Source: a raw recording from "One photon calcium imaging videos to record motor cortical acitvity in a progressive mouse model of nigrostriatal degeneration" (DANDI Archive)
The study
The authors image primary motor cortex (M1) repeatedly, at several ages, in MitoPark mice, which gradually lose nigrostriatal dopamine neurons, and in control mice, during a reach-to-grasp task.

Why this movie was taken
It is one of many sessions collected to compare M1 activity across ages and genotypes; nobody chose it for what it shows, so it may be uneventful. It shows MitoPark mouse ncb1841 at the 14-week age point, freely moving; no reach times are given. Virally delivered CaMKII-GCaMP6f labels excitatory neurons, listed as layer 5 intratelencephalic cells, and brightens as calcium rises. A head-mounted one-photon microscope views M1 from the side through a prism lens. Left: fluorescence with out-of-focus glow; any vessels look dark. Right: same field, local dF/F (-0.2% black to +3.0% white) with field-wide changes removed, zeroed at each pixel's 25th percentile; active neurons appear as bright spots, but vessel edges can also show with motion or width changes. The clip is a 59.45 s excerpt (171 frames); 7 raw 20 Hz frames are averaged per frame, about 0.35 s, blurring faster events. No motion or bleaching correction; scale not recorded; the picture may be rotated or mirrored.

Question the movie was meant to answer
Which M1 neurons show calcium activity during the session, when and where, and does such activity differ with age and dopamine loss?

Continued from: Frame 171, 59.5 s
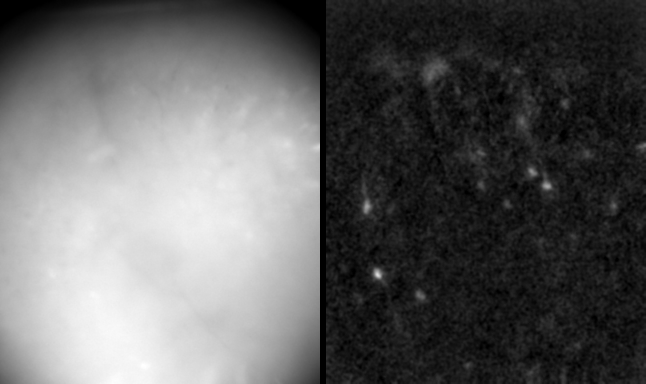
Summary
Excitatory M1 neurons take up calcium when they fire bursts, GCaMP6f brightens, and the signal decays as calcium is cleared. Here activity is sparse, about ten clear sources at a time, and keeps changing membership. At 0.0 s four somata dominate. Of two that stay strong, one declines smoothly from 0.7 s and the other bursts again near 3 and 6 s; neither stands out by 18.2 s. Other cells take brief, staggered turns, including a deeper group at 10.5 to 11.5 s and shallow cells at 12.6 to 14.7 s. Activity thins to a few sources near 17.8 s. Several mid-depth and shallow cells are recruited around 22 s, then diverge, and the busiest moment follows near 25.5 s, with about 25 sources. One shallow soma then peaks at 29.4 and 30.4 s and declines. After a lull near 42 s, a tight shallow group activates at 44.4 to 46.2 s. Another lull near 49 s precedes a broader, short episode at 51.4 to 51.8 s, and the clip ends with a few mid-depth and deep cells active. Recurrent streaks follow tissue shifts of under a pixel; most compact sources seen among them remain when the shift is allowed for.

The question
The movie answers this partly. It shows when and where individual sources are active: a few strong somata at 0.0 s, deeper somata at 11.5 s, many shallow and mid-depth sources around 25.5 s, a shallow cluster at 44.8 s, and mid-depth and deep cells at 59.5 s. Compact sources with matching raw spots are the safest; thin lines seen during tissue shifts are not. Firing rates, exact layers and cell identities cannot be read here. The movie does not answer whether activity differs with age or dopamine loss: it is one animal at one age, without reach times or a measure of dopamine loss. A one-minute clip from a control mouse at the same age averaged a similar number of active sources per frame, about 9 against 10, but labelling, noise and motion differ, so this is not a test.

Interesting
1. Active sources span much of the visible depth, some near the surface, although the labelled cells are listed as layer 5. They could be neurons in other layers, some interneurons, which CaMKIIα-driven vectors also reach (PMC10088982), or dendrites in cross-section. The spread is clear, its cause is not. Scaled histology with layer markers would test this.

2. Recruitment shifts, but some cells return. Sources at the same place are active at about 4, 19, 27 and 50 s, at 11, 33, 47 and 53 s, and at 48, 51 and 57 s. Neighbours that brighten together often diverge, as from 18.9 s, so shared input is not enough to set their firing. I am fairly confident of the repeats, less so of the cause. Aligning such repeats to reach times, with simultaneous electrophysiology, would test whether they mark the same movement.

3. Some somata show thin processes, probably apical dendrites, that remain when tissue shift is allowed for, at 28.7 to 31.1 s, 42.0 to 44.8 s and 58.4 to 59.5 s. The second shortens while its soma persists, perhaps because distal dendrites clear calcium faster, as dendritic transients do in other layer 5 neurons (PMC6974354), or because the weaker distal signal sinks into noise. Confidence is moderate. Two-photon imaging with sparse labelling and a calcium-insensitive marker would separate these.

